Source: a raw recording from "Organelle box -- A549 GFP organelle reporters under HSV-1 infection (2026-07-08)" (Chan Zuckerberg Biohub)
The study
Live A549 human lung adenocarcinoma cells, each well carrying one GFP-tagged organelle marker, are left uninfected or infected with mCherry-tagged herpes simplex virus 1 (HSV-1) at MOI 3 and imaged on a spinning-disk confocal.

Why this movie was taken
It is one of 21 infected fields (wells B5, C5) filmed with this marker, alongside 14 uninfected control fields (A5, D5). The collection follows organelle markers, cell form and nuclei with and without virus. This field was not chosen for what it shows and may be uneventful. Well B5, one field, four panels: top left, GFP-tagged ATP1B3 (plasma membrane marker), maximum projection that may not span the whole cell depth; top right, label-free phase, one plane; bottom left, the virus's mCherry, which fills infected cells, one plane; bottom right, Hoechst (DNA), one plane. Seven frames, at 0, 3, 6, 9, 12, 15 and 18 h after virus addition; 0.351 µm per pixel. Cells can move, divide or detach unseen between frames. Fluorescence is shown with gamma 0.7 and fixed contrast, and the brightest parts can saturate; bleaching, drift and focus are uncorrected. Fields of one well may overlap and are not independent replicates.

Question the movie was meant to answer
What, if anything, happens to the ATP1B3 signal, cell shape, nuclei and viral mCherry over 18 h after virus is added, and how does this compare with uninfected wells?

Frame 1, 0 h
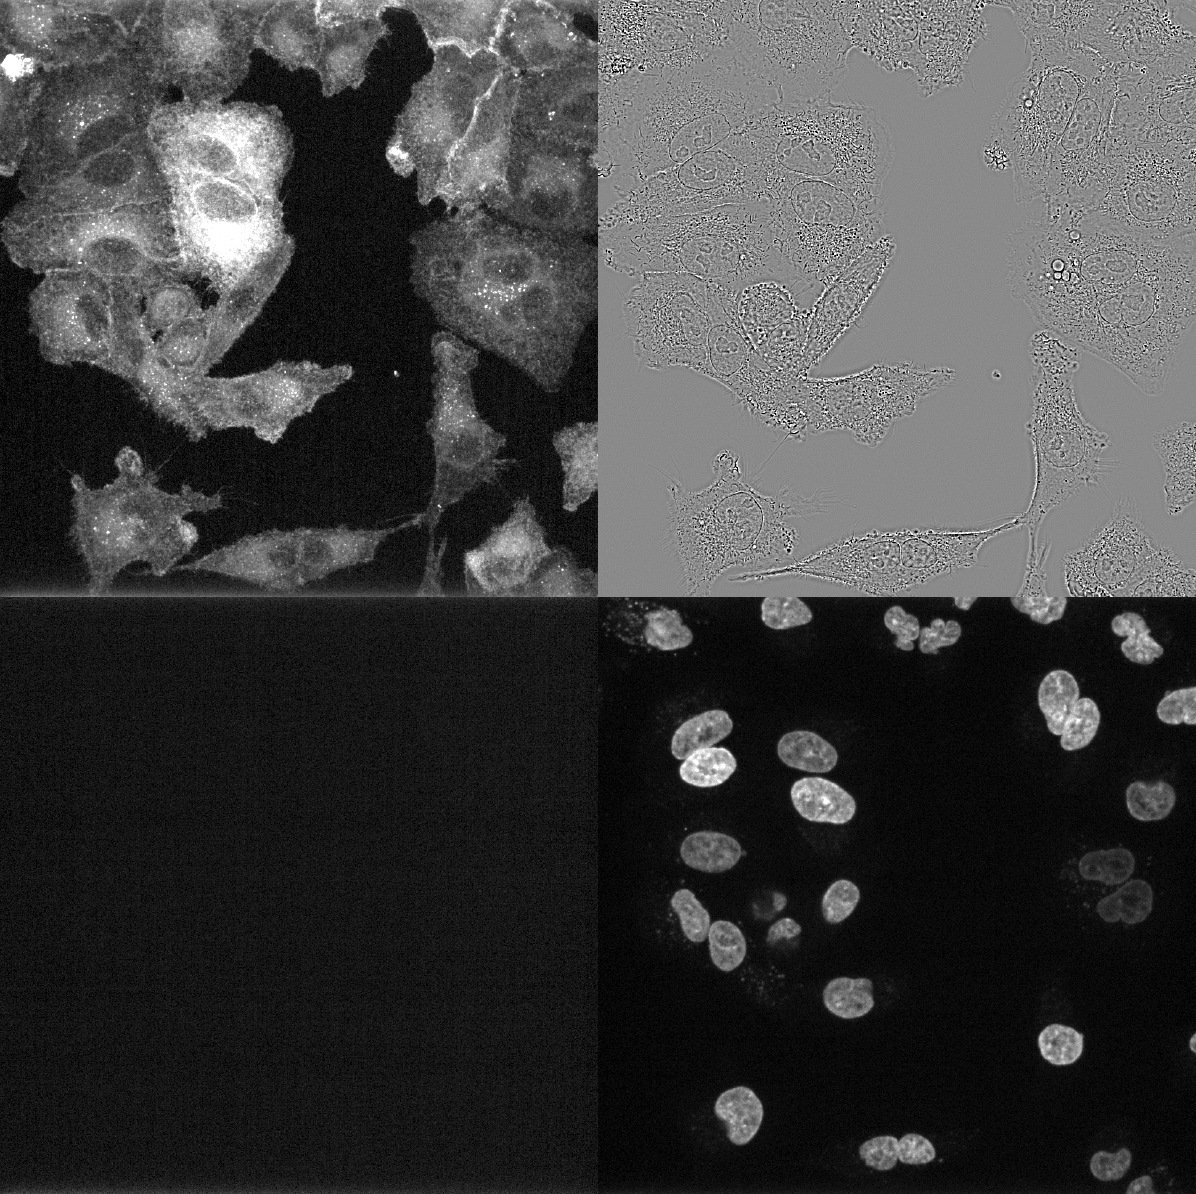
These A549 lung epithelial cells carry GFP on ATP1B3, the β3 subunit of the Na,K-ATPase. From other work, β subunits pair with the catalytic α subunit in the ER, and the complex travels through the Golgi to the plasma membrane, where it exports sodium and imports potassium. HSV-1 fuses with the cell, sends its capsid to the nuclear envelope and releases its DNA into the nucleus. There it takes over transcription, and later it uses host membranes to build enveloped virions. At MOI 3, about 95% of cells should receive at least one infectious particle, so the experiment asks how nuclei, adhesion and this pump subunit fare as viral genes switch on.

For now the cells look uninfected. mCherry is absent, as expected before viral gene expression. Cells lie flat in islands or spread singly with thin processes, and their nuclei have textured chromatin, with nucleoli in phase. ATP1B3 marks cell contacts and edges, and perinuclear puncta are probably endosomal or Golgi pools. Two adjacent cells express far more, and their perinuclear rims suggest protein still in the ER. Two small rounded cells with compact, irregular DNA may be dying or newly divided, too early to blame on virus.

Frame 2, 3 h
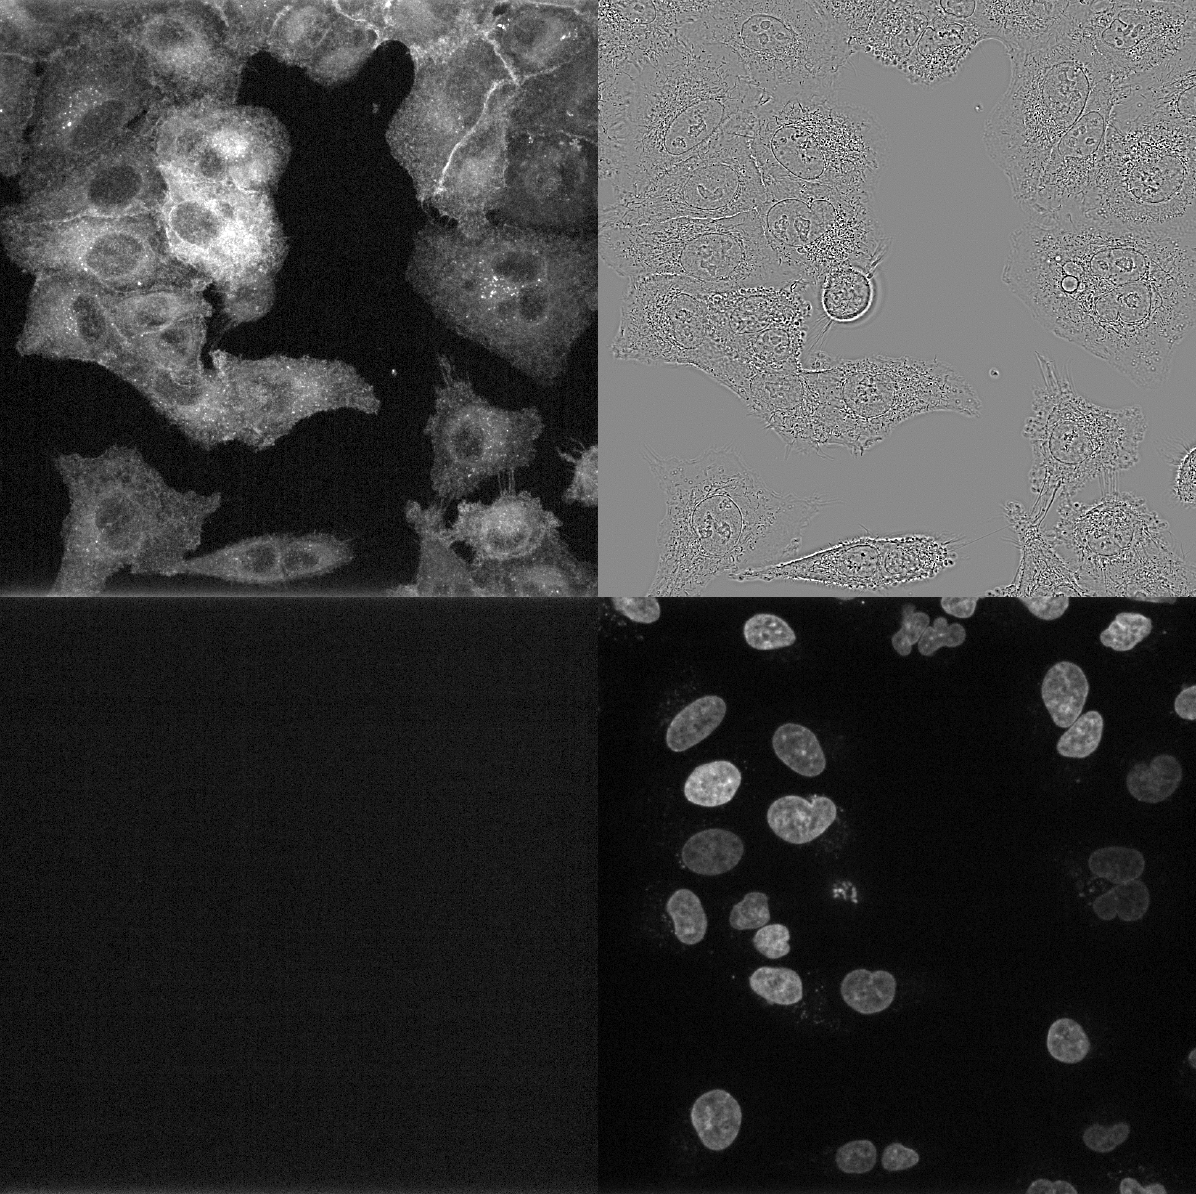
The cells are still running their normal programme of division, spreading and migration, with no detectable viral takeover. mCherry remains at background, which does not exclude entry: from other work, HSV-1 immediate-early genes can be active by 3 h, before a fluorescent reporter accumulates enough to see.

The spindle-shaped cell beside the bright pair has rounded up, held by retraction fibres, and its DNA has broken into small dense clumps. This is most likely prometaphase, as condensed chromosomes and loosened adhesions fit mitosis better than virus-driven rounding, though early death is possible. The two small rounded cells have flattened and their nuclei have filled out, so they were probably new daughters rather than dying cells. Solitary cells have drawn in long processes and changed shape, as motile cells do.

ATP1B3 still marks contacts. The bright pair has dimmed, and one cell now concentrates signal beside its nucleus, probably in the Golgi; export, lower expression or bleaching could explain the dimming. Nuclei keep textured chromatin and nucleoli.

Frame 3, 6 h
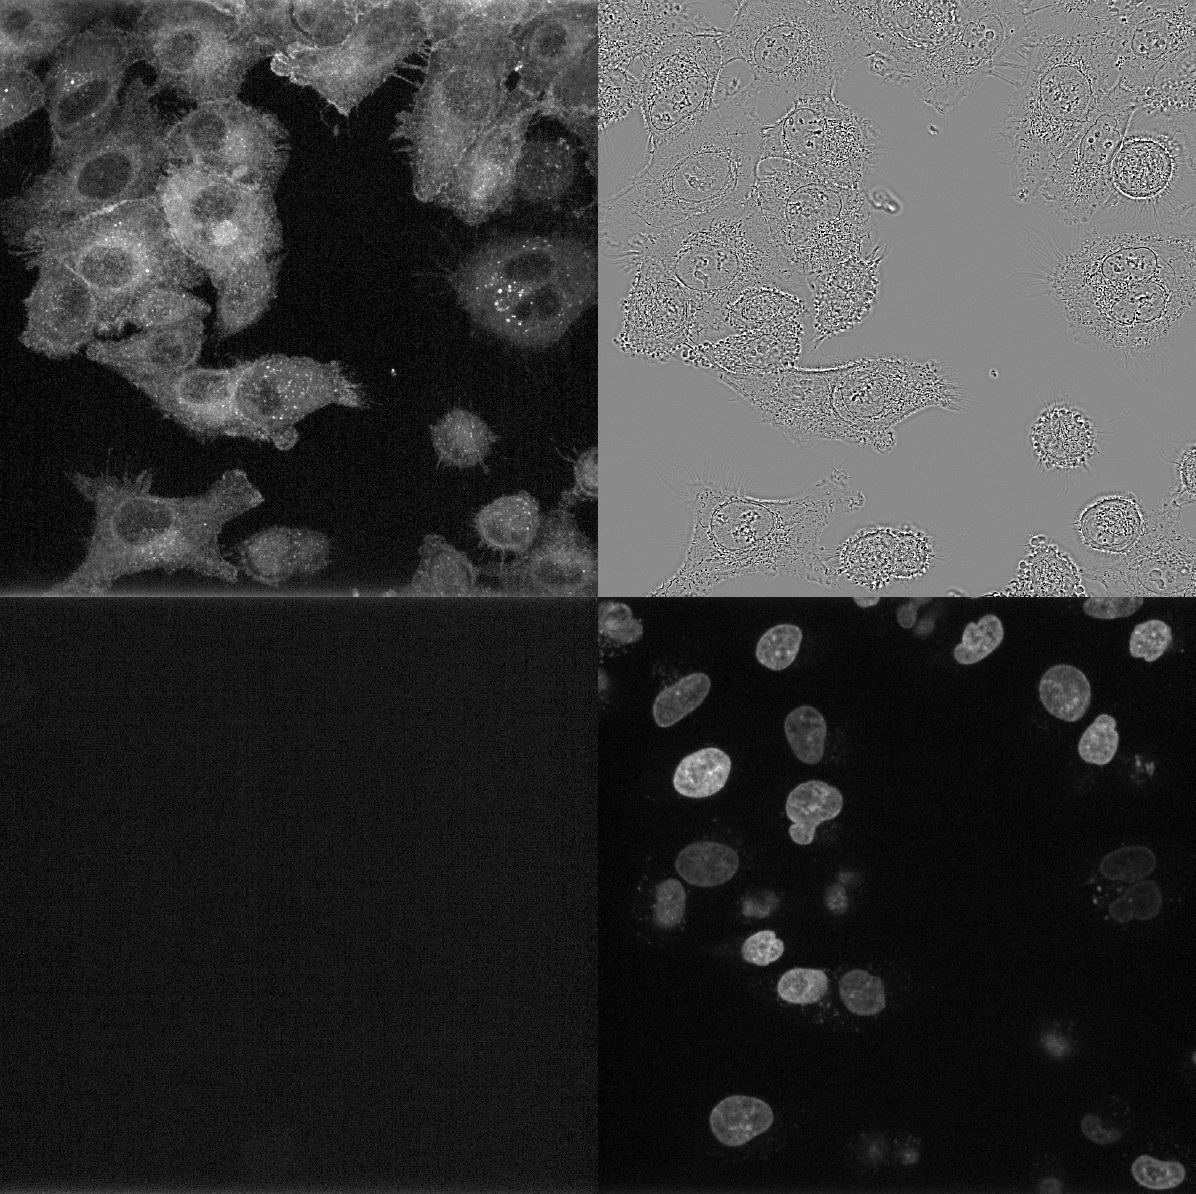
Cells are now pulling in their adhesions and contracting as the first viral reporter appears. Several poorly anchored cells, including the star-shaped one and the spindle-shaped pair, have become compact and granular. The large binucleate cell has shrunk, leaving retraction fibres. Nuclei of the compact cells blur or fade in Hoechst, probably because rounding lifts them out of the plane. mCherry is just above background in one half of the compact pair, so this is probably two apposed cells rather than one binucleate cell, and in two cells cut by the field's edges. Viral expression has therefore begun in a few cells, but most contracting cells are still negative. Uninfected D5 cells go on spreading over the same hours, which favours early cytopathic effect, though motility, mitosis or stress could contribute in any one cell.

ATP1B3 has faded from the long contact between two neighbours, while puncta are brighter in the large binucleate cell and some others. Internalised pump may be collecting in endosomes, though contraction also concentrates signal. The bright pair keeps dimming, leaving one compact, probably Golgi, patch.

The putative prometaphase cell has partly respread with blurred DNA; completed division is not evident. Another cell has rounded with faint, clumped DNA, either mitotic or dying.

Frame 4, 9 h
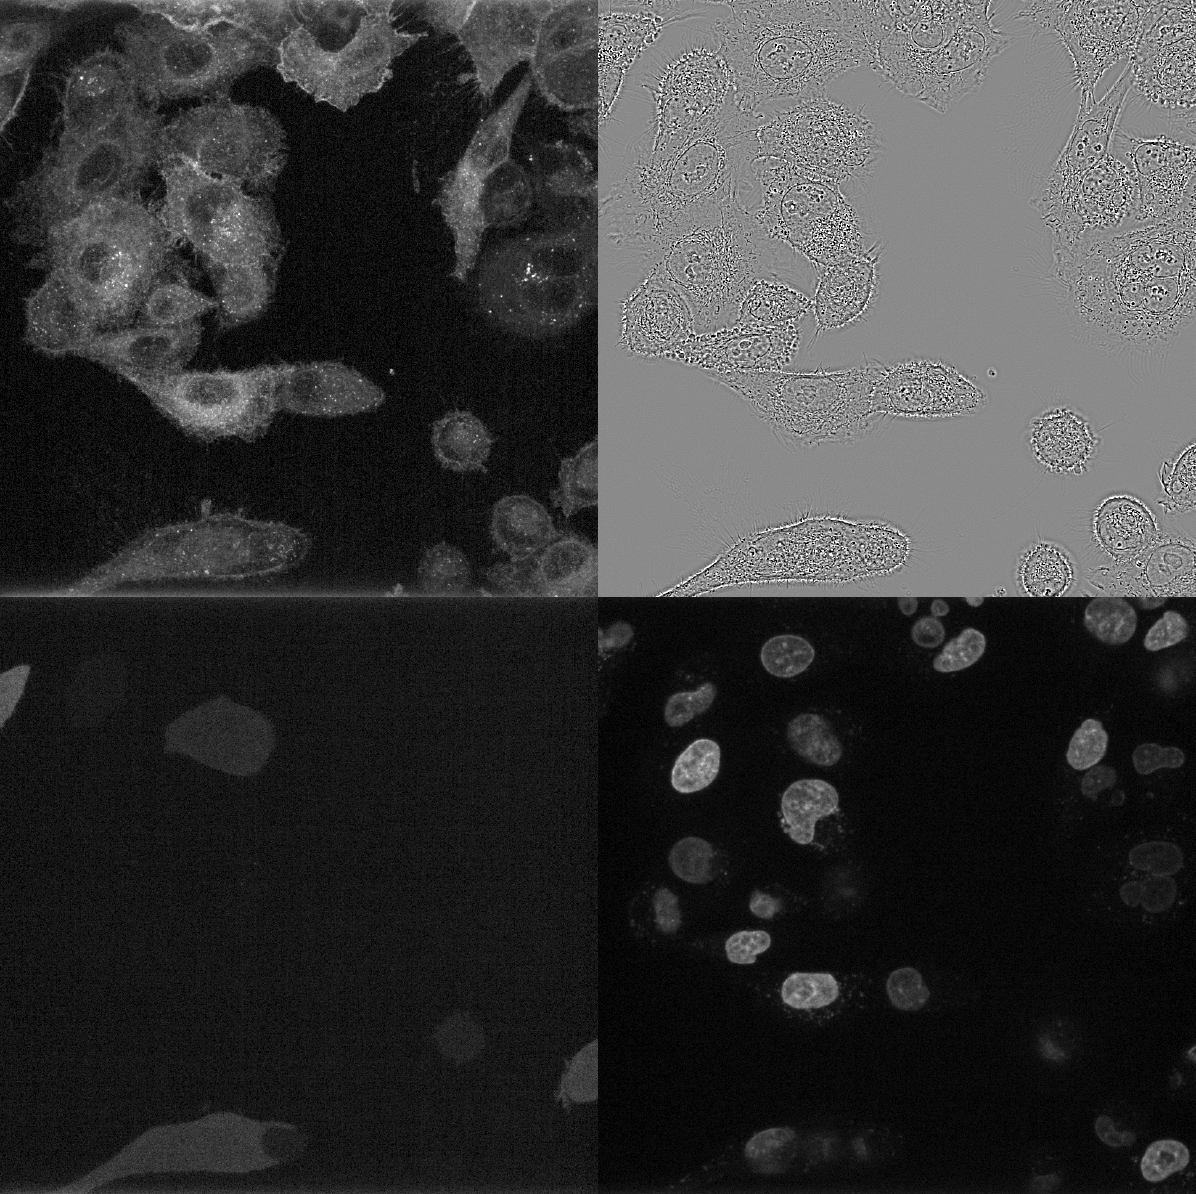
Viral gene expression is now strong in some cells and is spreading unevenly. mCherry fills at least five cells and is faint in one or two more, while most remain at background. At MOI 3 this probably reflects differences in genome dose and in when viral transcription starts, so mCherry-negative cells may still be infected. In other work, onset varied by more than 3 h between cells under a common infection protocol (PMC5671993).

The isolated rounded cell and the compact cell at the right edge are now clearly positive, so their contraction at 6 h could have been early cytopathic effect. But other compact cells remain negative, and one positive island cell is still attached to its neighbours. The large spread cell and the compact pair now form one granular spindle. Even mCherry fills most of it and seems to enclose two of its three blurred nuclei, so the spread cell may have fused with one partner, although tight overlap could look the same. The dimmer end is probably the other partner, and its sharp boundary shows that its cytoplasm is still separate.

ATP1B3 still outlines positive cells. In the mCherry-negative bright cell, the compact patch has scattered into puncta, suggesting Golgi or endosomal reorganisation, not clearly viral. The rounded cell with clumped DNA was probably mitotic: two dim, lobed nuclei now lie there.

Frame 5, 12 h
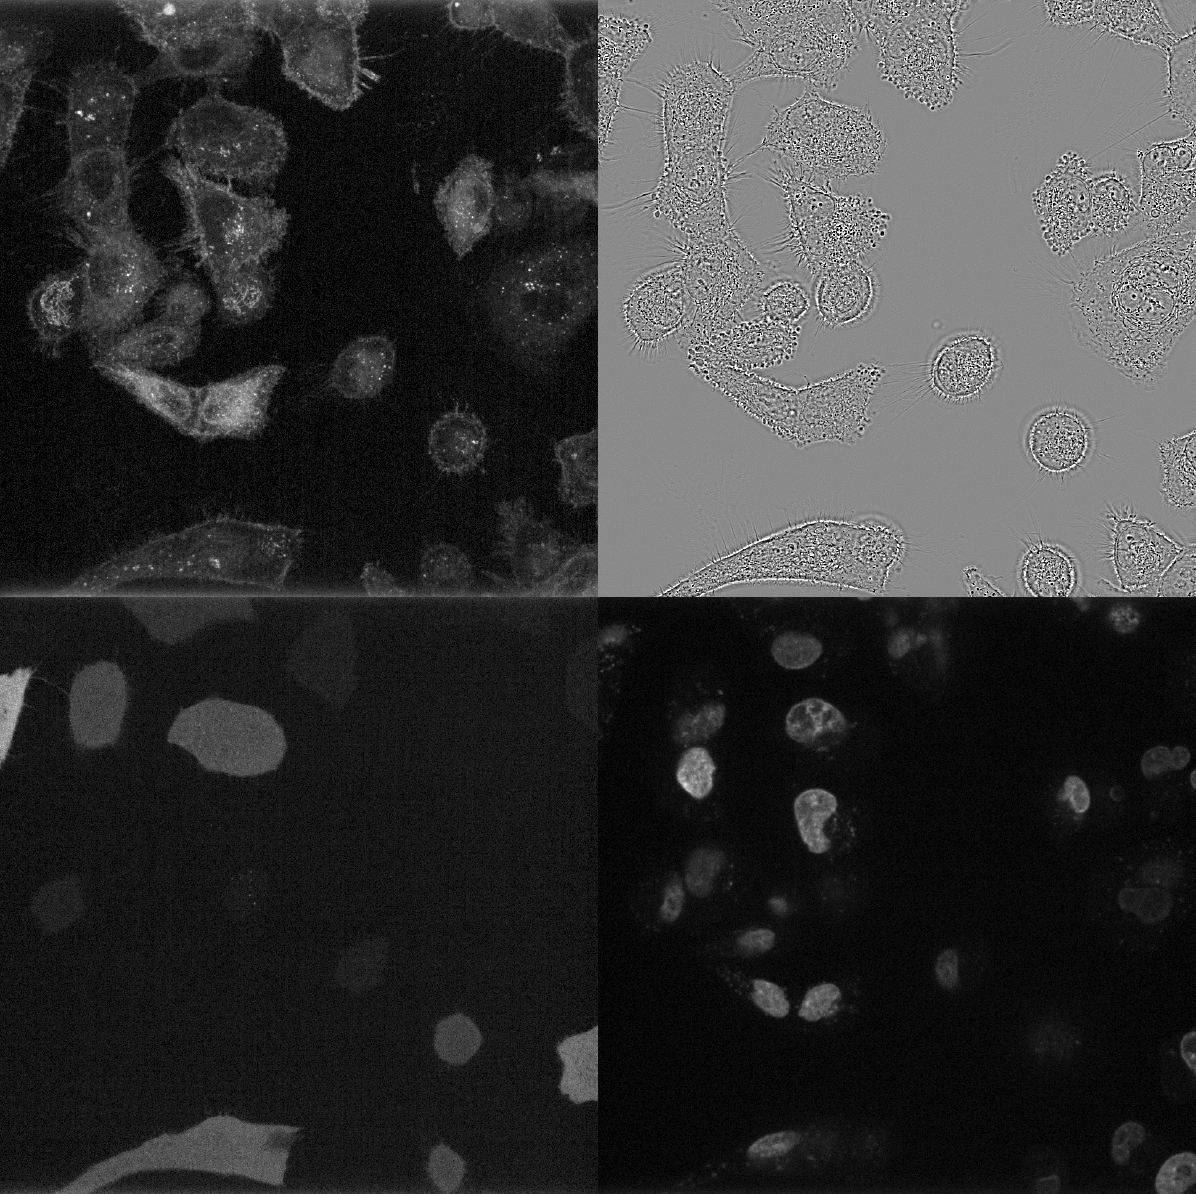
Viral gene expression is spreading through the population as the island comes apart. Earlier mCherry-positive cells have brightened, and several others are newly or more clearly positive. Staggered onset still fits the initial inoculum better than spread from neighbours. Gaps and retraction fibres have opened between island cells, including mCherry-negative ones, so loosening doesn't track the reporter exactly.

In the large positive island cell, chromatin has become bright patches around dark areas. From other work, viral replication compartments displace host chromatin this way (PMC6832731), though nucleoli or focus could contribute.

Another cell, at the island's free edge and not one of the original bright pair, has apparently divided: two nuclei, each little more than half the former area, now sit in adjoining mCherry-negative cells. Its ATP1B3 rose by 9 h and stays high, so these cells still make or retain the pump. HSV-1 usually arrests the cycle, but infected cells can divide (PMC5676043), so infection isn't excluded. Its former neighbour has detached, rounded and become faintly positive.

Elsewhere diffuse ATP1B3 has fallen to about a third of its starting level, but barely fell in uninfected D5 cells. Bleaching alone therefore can't explain it; reduced synthesis, degradation or redistribution is likely. In two compact cells, both faintly positive, ATP1B3 forms worm-like networks, perhaps reorganised Golgi or surface folds.

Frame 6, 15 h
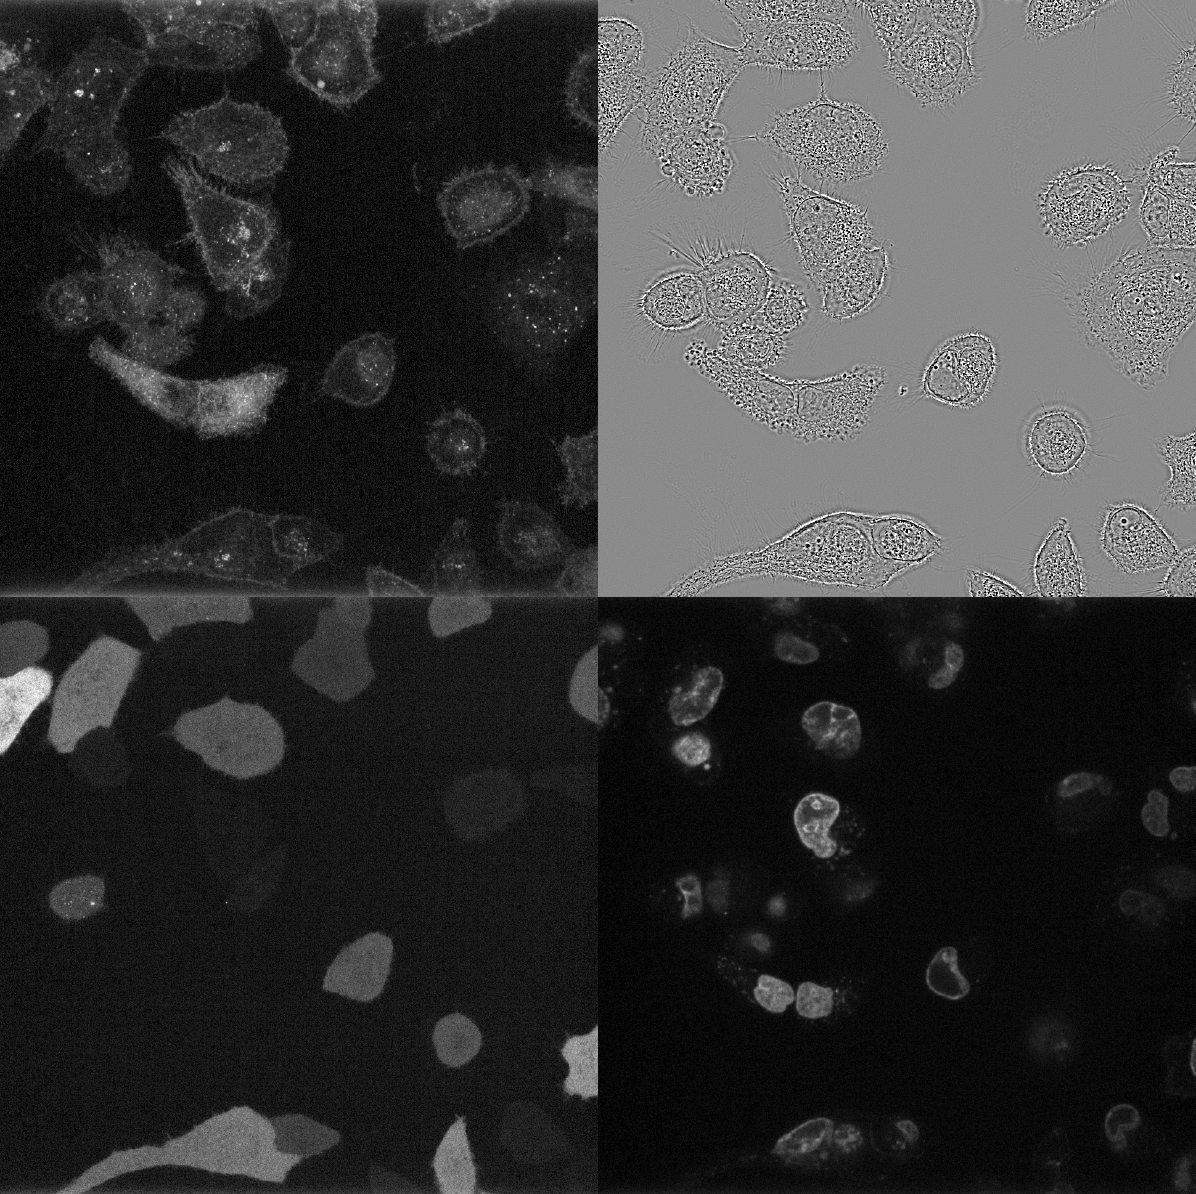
The virus is now remodelling nuclei in several cells, not just expressing its reporter. The isolated, formerly spindle-shaped cell has become strongly mCherry-positive; its nucleus has swollen from a small, filled oval into a thin chromatin rim around a Hoechst-poor interior. The large positive island cell's chromatin has become peripheral bands and strands, and other positive cells show similar patterns. This strengthens the replication-compartment reading: viral DNA synthesis is probably pushing host chromatin toward the nuclear envelope, although focus still affects individual nuclei.

Late starters have joined in, including a compact oval cell and its neighbour near the large binucleate cell, and faintly the remaining bright-pair cell with the curved nucleus. The long positive spindle's dimmer partner, an earlier starter, has brightened. The ATP1B3-rich daughters remain mCherry-negative with filled nuclei, consistent with absent or delayed infection.

ATP1B3 still lines the surface and daughter contact, so the plasma membrane persists. In one compact cell that is now clearly mCherry-positive, the worm-like network has given way to puncta, probably through Golgi or endosomal reorganisation, though flattening surface folds could also explain it. No lysis is evident.

